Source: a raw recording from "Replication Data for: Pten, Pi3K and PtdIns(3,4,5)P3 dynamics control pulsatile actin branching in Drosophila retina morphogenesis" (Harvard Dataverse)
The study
The authors film living Drosophila retinas (pupal, inferred; exact age not recorded) and compare wild-type eyes with eyes in which Pten, Pi3K or Rac is altered, using reporters of junctions, F-actin, myosin II, Abi, PIP3, Rac1, Pi3K and Pten. Pi3K makes PIP3 and Pten removes it.

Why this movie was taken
It is one of several recordings of the same reporter in pten3 mutant, wild-type and Pi3K21B mutant eyes, collected for comparison. This eye is mutant for pten3 (EGUF method). Grey is ubi-GFP::Abi, a subunit of the WAVE regulatory complex. Single panel, confocal, face-on view of ommatidia. In general, each ommatidium has four cone cells inside two primary pigment cells, surrounded by lattice cells and bristles. 60 frames about 60 s apart, 0 to 59.0 min; 0.106 µm per pixel. No stimulus is recorded. Each frame is a z-aligned, Gaussian-smoothed z projection, so depth is lost; no drift correction is listed. The eye is curved and the slab thin, so dark edges, changes in visible area and fading can reflect focus drift or bleaching. Brightness cannot be compared between movies.

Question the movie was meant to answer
Where is Abi found in a pten3 mutant retina, and does its level or distribution change over about an hour?

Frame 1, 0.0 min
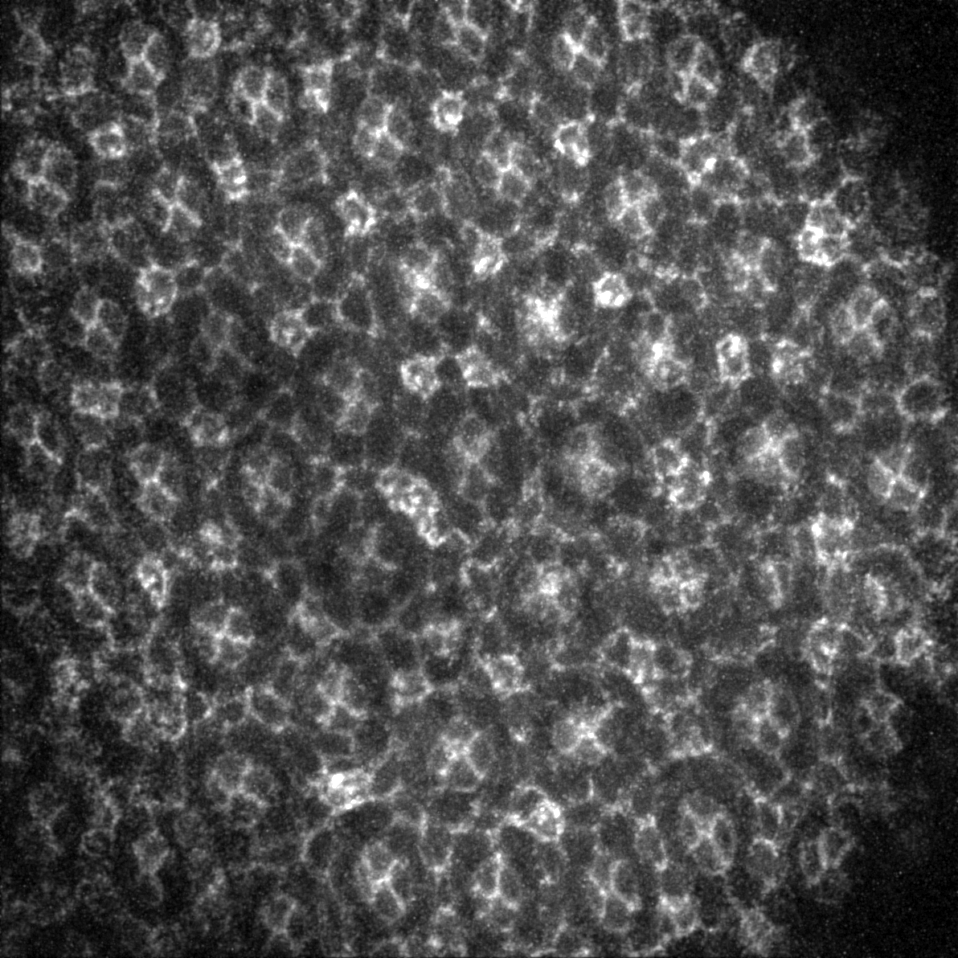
The pupal eye is an epithelium shaping itself into a lattice: four cone cells sit inside two primary pigment cells in each ommatidium, and lattice cells and bristle groups fill the space between. Abi belongs to the WAVE complex, which, when activated by Rac, drives Arp2/3 to build branched actin. In other cells, that actin pushes membranes outward and helps contacts expand against myosin-driven shrinkage. PIP3 can promote Rac and WAVE activity at membranes; Pi3K makes it and Pten removes it, so a pten3 eye is expected to hold excess PIP3, though PIP3 is not measured here. The movie asks where Abi sits without normal Pten, and whether that changes over an hour.

At the start, Abi is concentrated at cell contacts, most clearly where cone cells meet, giving crosses or H-shaped figures inside dimmer primary pigment cells. Small, compact cells between ommatidia, probably bristle groups, carry some of the strongest Abi, as bright rings and clumps. Lattice cells have thinner, patchy Abi along their borders, and in places several lie between neighbouring ommatidia, so the lattice looks irregular. Blurred central cone groups may simply lie at another depth. One frame cannot show whether Abi is pulsing, or whether this pattern differs from wild type.

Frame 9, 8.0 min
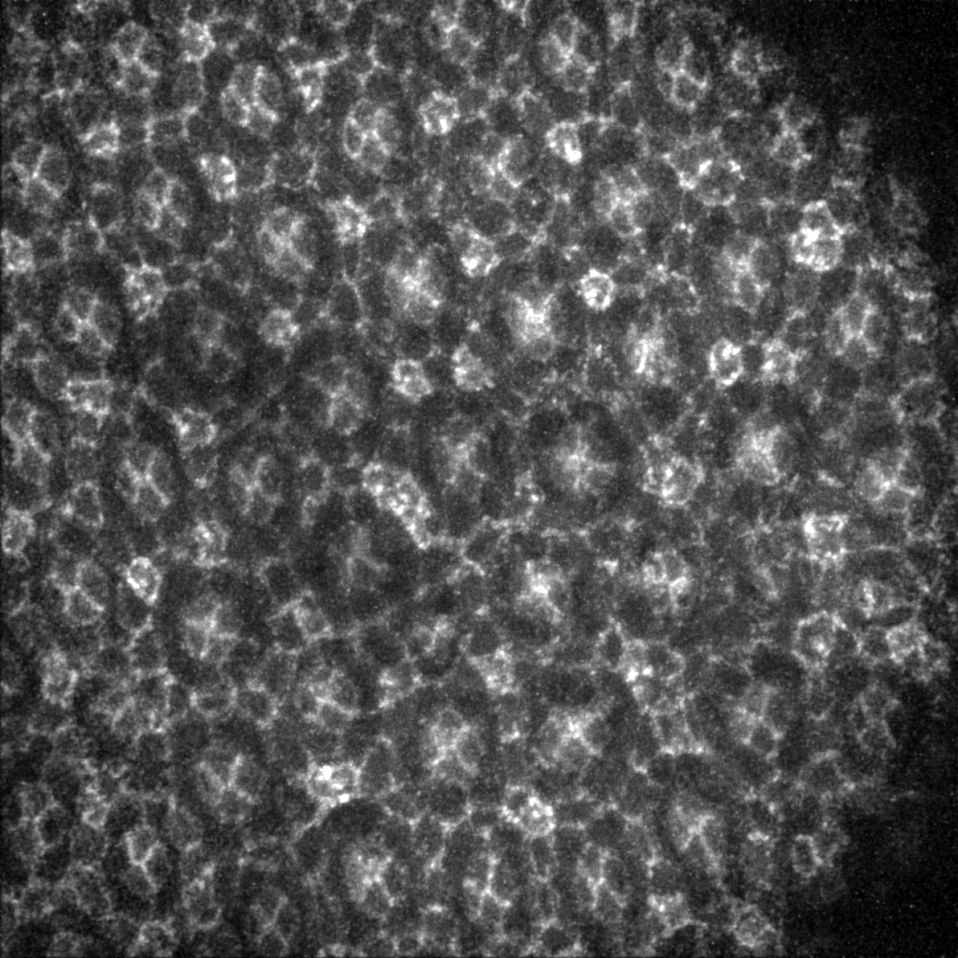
Over these eight minutes the eye keeps its Abi pattern: the same cone-cell contacts and compact interommatidial cells stay enriched, with no clear tissue-wide rise or fall. A small, probably bristle-group, ring near the upper centre remains bright throughout, so its high Abi is sustained rather than a brief burst. WAVE complexes probably come and go at membranes within seconds, so a steady ring may mean balanced recruitment and loss, though this movie cannot measure turnover.

Within that stable pattern, lattice cells and some bristle groups redistribute Abi along their borders: patches brighten, break up or shift between minutes while the cells largely keep their positions. This fits local, short-lived WAVE recruitment, but such small changes are close to frame-to-frame flicker and do not establish pulsing. Several cone groups lose their crisp crosses and look feathery, more likely because the sampled depth changed than because Abi left the contacts.

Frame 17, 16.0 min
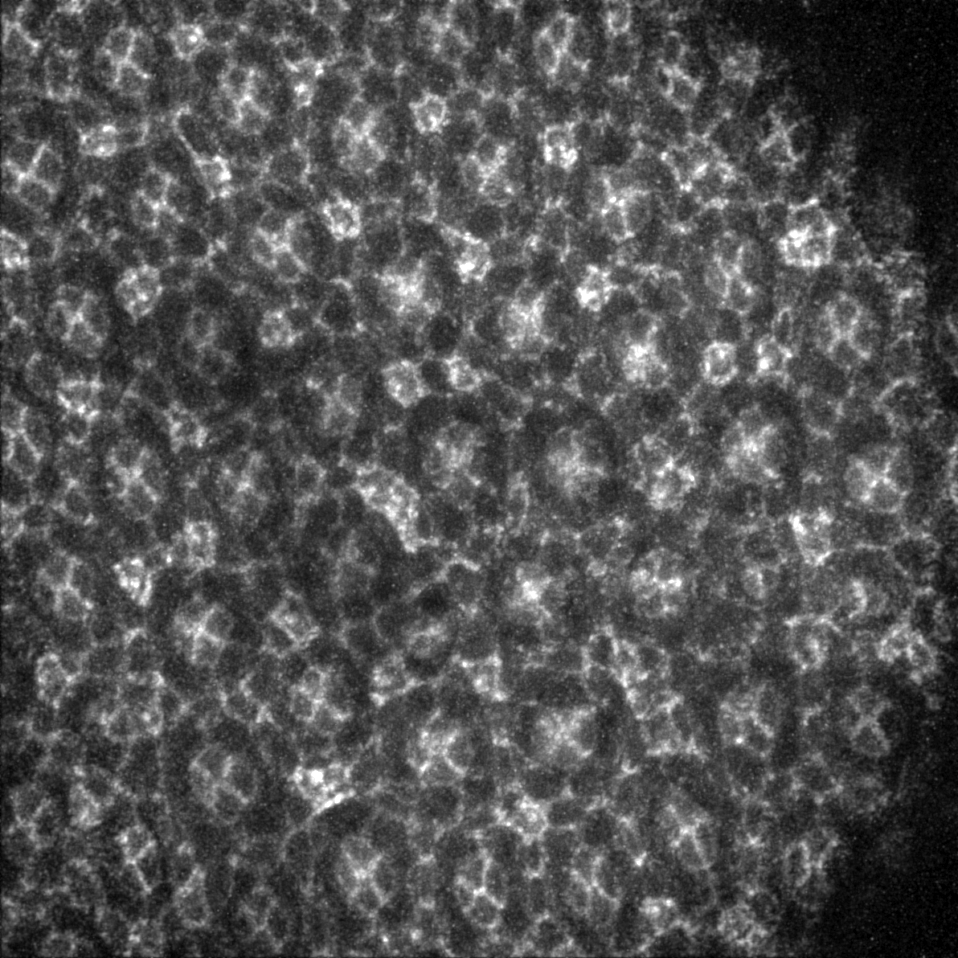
Abi stays at the same contacts, and even inside individual cell groups its brightest sites hold still while weaker borders vary, so the mutant epithelium keeps a stable pattern at most sites. The small ring followed earlier keeps its rim and a bright spot just inside one side; its outline looks ragged at 16 min, but that is a single frame. A similar ring nearer the eye's edge persists too. In the large rosette near that edge, the strongest patch stays within about half a micrometre of one inner position. A bright spot inside a rim may be one sensory-bristle cell enclosed by another, though no cell-type marker shows this.

The clearest change is at a weaker lattice border. A thin contact running out from a cluster toward the eye's upper left is faint at 12-13 min and gains Abi along its whole length at 15-16 min. Local WAVE recruitment could do this, but so could the contact tilting into the sampled slab. Several feathery cone groups regain clear crosses, supporting the view that Abi had not left them. There is no clear neighbour exchange or tissue-wide change in Abi, and nothing here shows whether excess PIP3 maintains the pattern.

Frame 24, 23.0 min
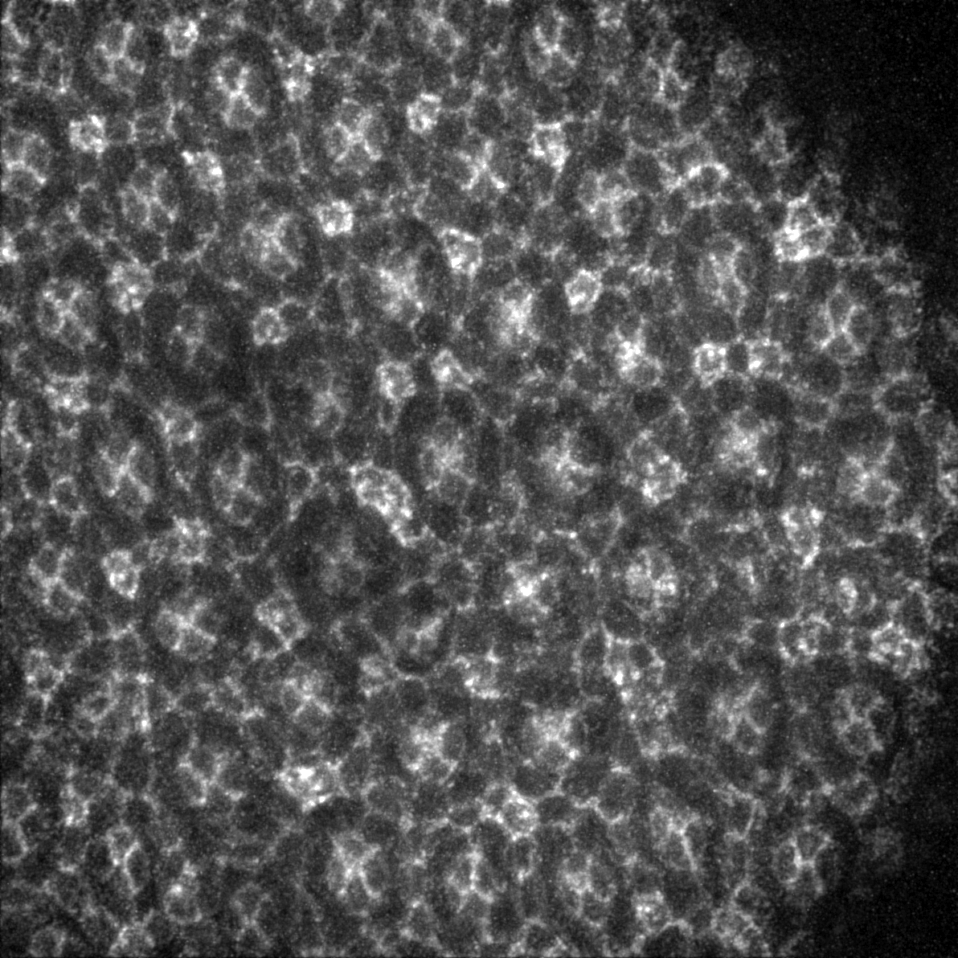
The eye keeps the same Abi pattern, and its clearest change is a gain of Abi at one contact. In a patchy group between ommatidia near the eye's edge, the arc that forms one side of a rounded cell strengthens from about 18 min, and the cell is ringed by Abi from about 20 min. This outlasts single-frame flicker, so Abi is probably accumulating at that contact through sustained WAVE recruitment, although a slow depth change could add to it.

The small ring is closed again at 17 min and stays so, with its bright inner spot in the same place, so its ragged look at 16 min was brief and no Abi was lost. The neighbouring large rosette looks more open as its compartments become easier to see, but its brightest patch does not move. The thin border toward the eye's upper left, which had faded after 16 min, is traced by Abi again at 20-22 min, so enrichment there can return within minutes. Some cone crosses sharpen while others blur, again favouring depth. Lattice cells show no clear neighbour exchange, and Abi has no sustained tissue-wide trend.

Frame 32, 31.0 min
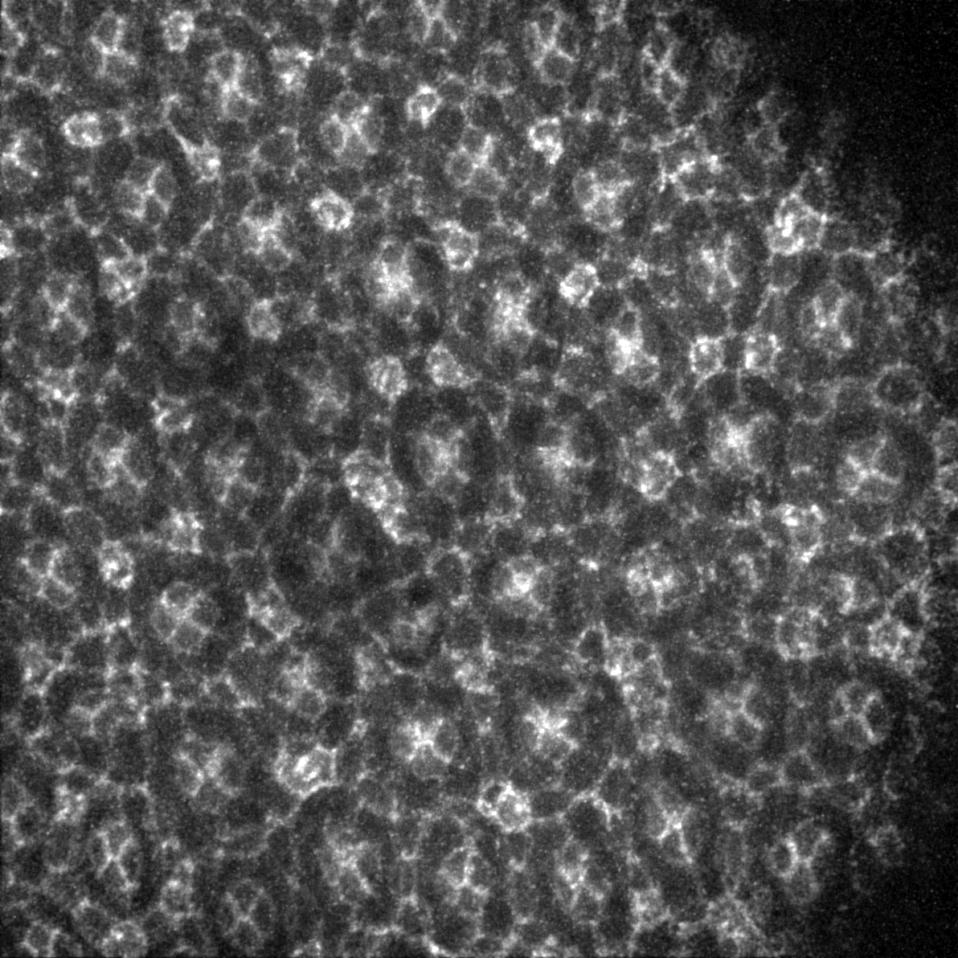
The mutant eye still holds Abi at the same contacts, and the contact that gained Abi near the eye's edge keeps it. Its arc looks more broken in single frames such as 31 min, but its average Abi level stays about where it was at 24 min, so this enrichment has lasted at least eight minutes. The thin border toward the eye's upper left lights up again along its whole length from 29 min and is brighter at 31 min than at any time before. Repeated gain and loss at one contact fits local, short-lived WAVE recruitment, though repeated tilting of the contact would look similar.

In the bright group between the lower ommatidia, a rounder rim becomes clear from about 26 min around inner clumps, whose brightest one stays in place. A wide, box-like group near the eye's left side narrows, suggesting its cells change shape or rearrange. The elongated cluster beside the dim ommatidium keeps a nearly constant Abi level, so high Abi can be sustained for tens of minutes. Cone crosses sharpen and soften without common timing. There is no clear neighbour exchange, and Abi shows no sustained tissue-wide rise or fall.

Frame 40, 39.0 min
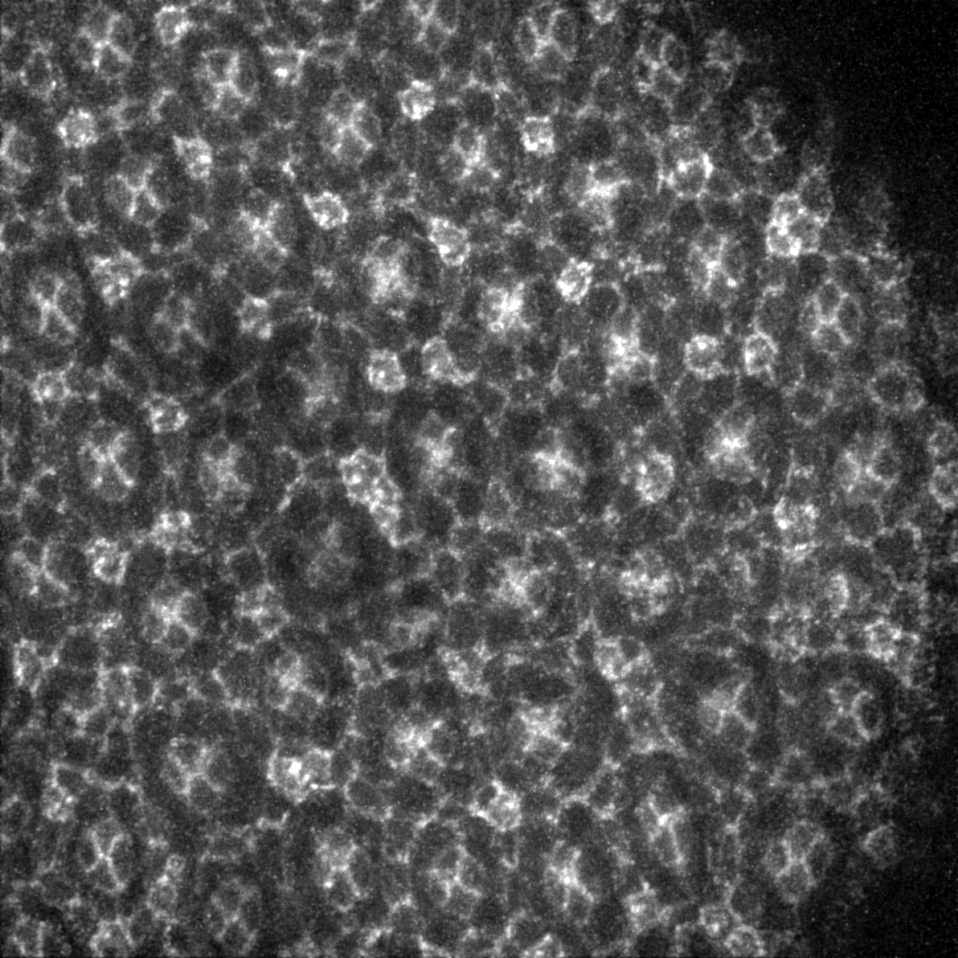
One compact, probably bristle-group, cluster changes shape over these eight minutes while the tissue-wide pattern holds. The box-like group near the eye's left side rounds up into a ring about 4-5 µm across by 33-36 min, with a bright spot inside, and keeps that form to 39 min. Its cells have probably tightened around a central cell, with Abi on both the rim and the spot. This lasts too many frames to be flicker, though a slow change in sampled depth could contribute.

Farther up, the long border between lattice cells stays bright to 32-33 min and fades by 34-35 min, so its latest enrichment lasted about five minutes. Local WAVE recruitment along that contact has probably fallen, although the contact may have tilted out of the slab. The large rosette near the eye's edge still shows several Abi-lined compartments, and the group between the lower ommatidia keeps both its rounded rim and its bright inner clump. A faint, straight border beside the dim ommatidium is traceable through 36 min and looks fragmented at 39 min. Cone contacts stay enriched, with no clear neighbour exchange or sustained overall Abi change.

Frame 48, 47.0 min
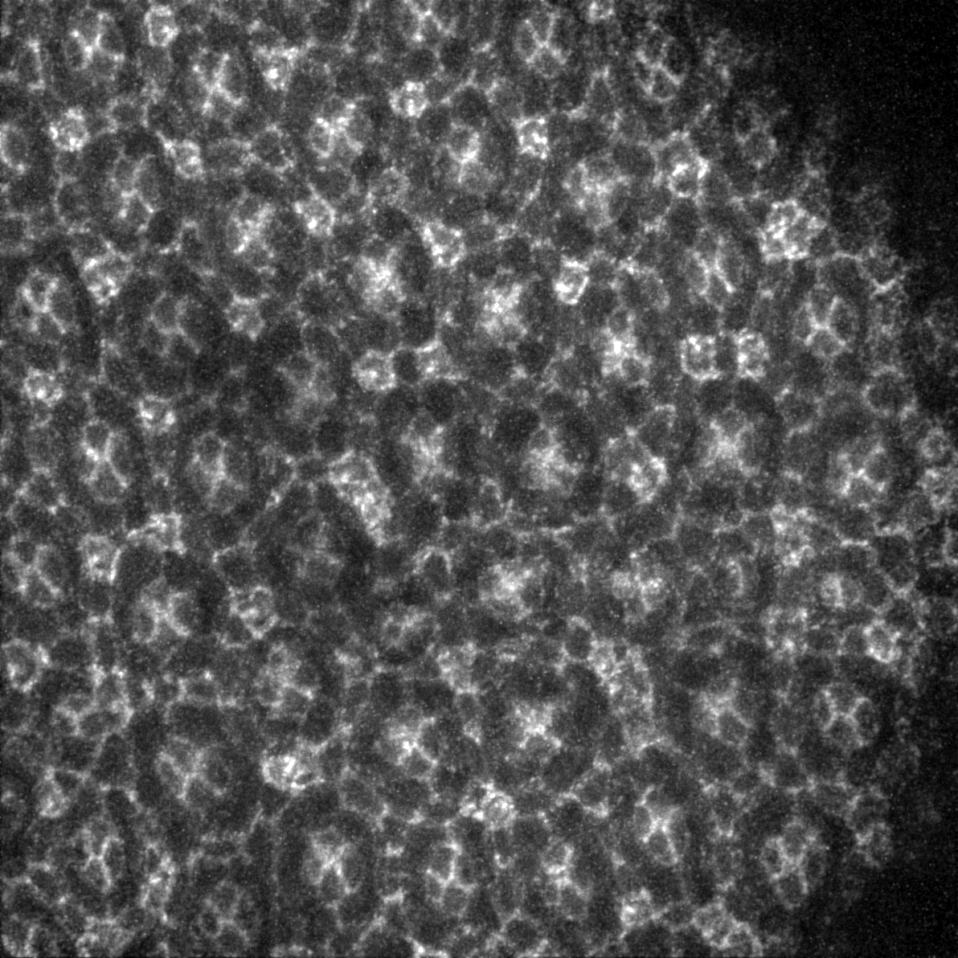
The mutant eye continues to hold Abi at cone contacts and in compact, probably bristle-group, cells, while enrichment along weaker lattice borders comes and goes. The long border toward the eye's upper left regains Abi along its length at 41 min, fades by 42-44 min, and is partly traced again at 45-47 min. Because the same contact keeps brightening and dimming, repeated local WAVE recruitment is a reasonable reading, but tilting in and out of the slab remains possible. The straight border near the dim ommatidium is reduced to separate fragments by about 43 min and is hard to trace by 46 min, so this loss is slower.

A small cluster near that ommatidium looks ring-like at 42-43 min and diamond-shaped by 47 min, with its bright inner spot and its Abi level unchanged. The elongated cluster also stays strongly enriched, and the paired rings toward the eye's edge persist with squarer outlines. Abi at compact clusters is therefore steadier than at lattice borders. There is no clear neighbour exchange or sustained tissue-wide change, so these local shifts do not add up to a visible reorganisation of the lattice.

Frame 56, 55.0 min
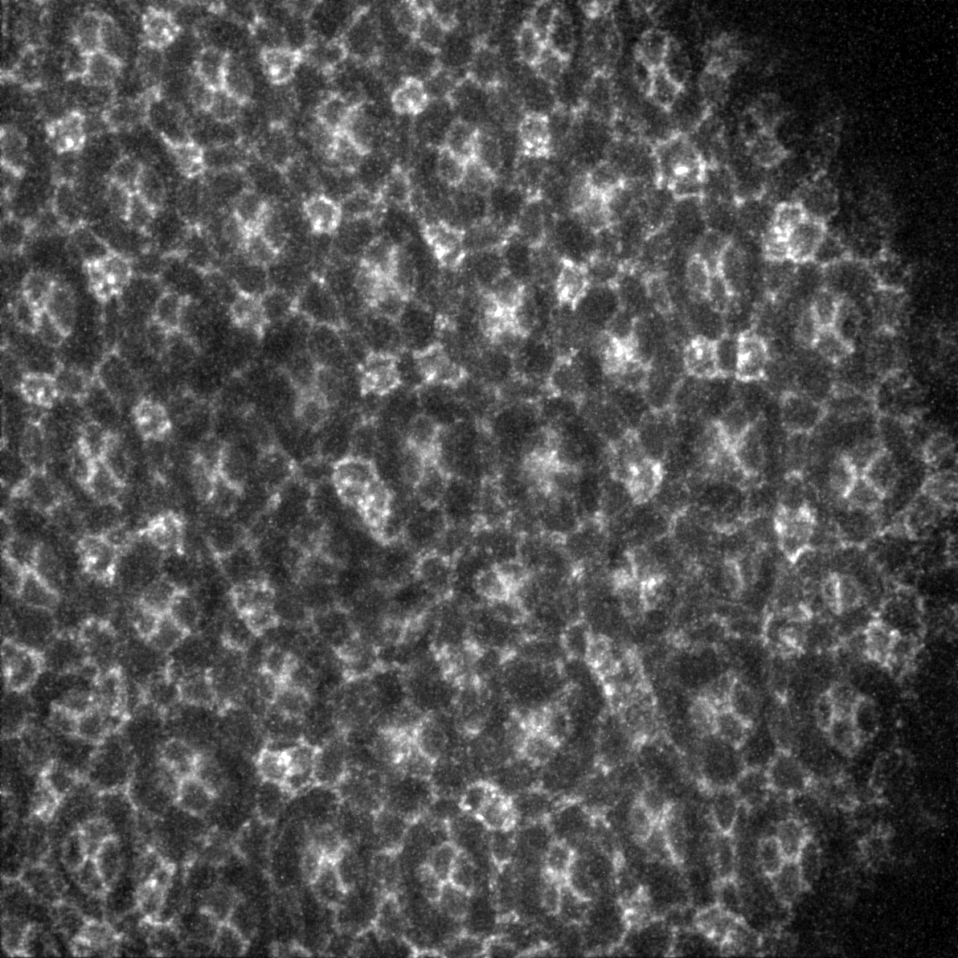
Abi remains enriched at cone contacts and in compact, probably bristle-group, cells, whose outlines change modestly while their rims and bright inner spots persist. One cluster between the upper ommatidia looks partly open at 47-48 min, is rounder by 51-52 min, shows a brief gap at 54 min, and is ringed again at 55 min. Its neighbour keeps a rim but becomes more triangular from 53 min. The small bright ring nearby narrows by 55 min without losing its inner spot. These shape changes are not synchronised, which argues against a single tissue-wide pulse and fits cells adjusting locally, with Abi carried on their contacts.

One of the paired clusters near the central dim ommatidium broadens from about 52 min, drawing out a short Abi-rich corner. A long border toward the eye's upper left is traced by Abi at 50-51 min and less clearly afterward, another brief enrichment at that contact. Slight depth shifts could sharpen or open some outlines. The lattice shows no clear neighbour exchange, and Abi has no large tissue-wide change.

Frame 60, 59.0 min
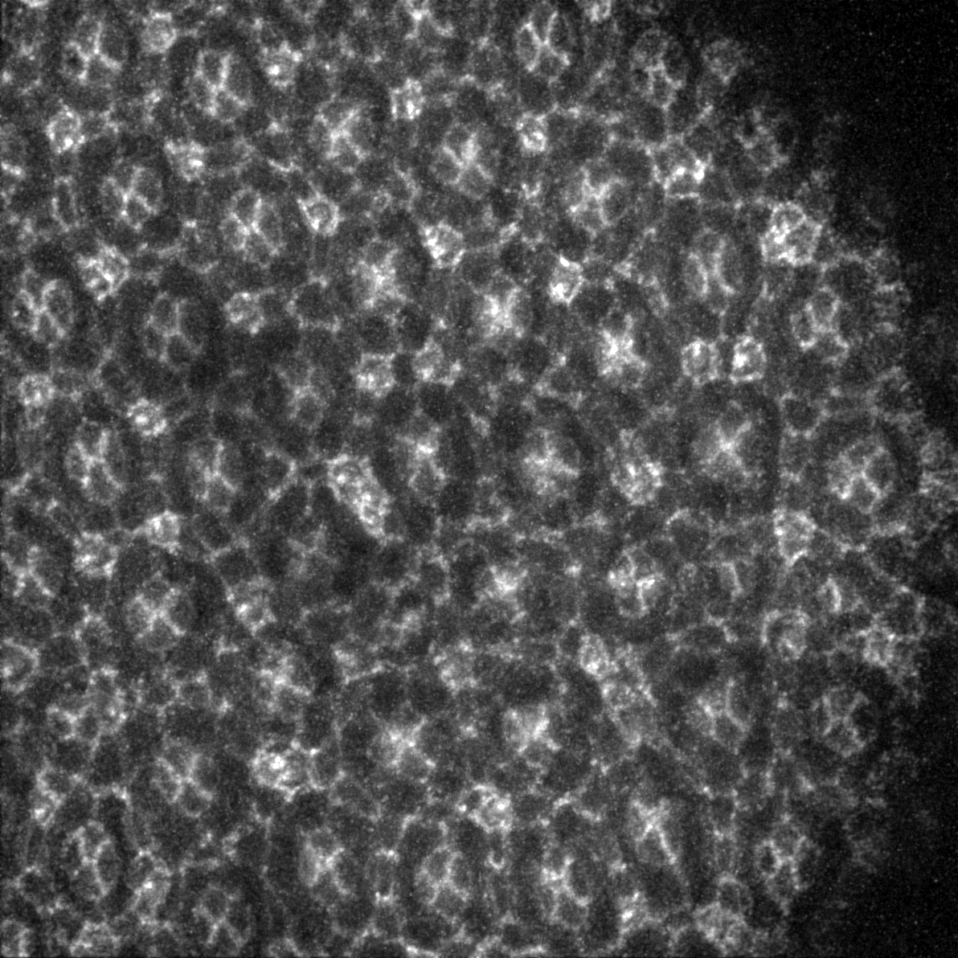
The mutant eye ends the hour with Abi still held at cone contacts and in compact, probably bristle-group, cells. In a cluster near the eye's edge, a strong inner patch stays in place to the last frame, while an arc along the lower rim varies and joins it into a clearer ring at 58-59 min. Abi has therefore not moved from the patch to the rim; the rim has varied around a stable bright site. Another cluster, more triangular at 55 min, is rounder again by 57 min, so such shape changes can reverse.

Cone groups keep their crosses, sharper in some than in others, most likely through depth. Across the movie, the placement of Abi is steady. Whole-field brightness stays within a few per cent, and bright sites end about 8% dimmer on average than they began, a drop that bleaching or focus could explain. Weak lattice borders fluctuate most, with no clear neighbour exchange. Whether losing Pten alters the level or the fluctuations needs matched wild-type measurements, and PIP3's role remains untested here.

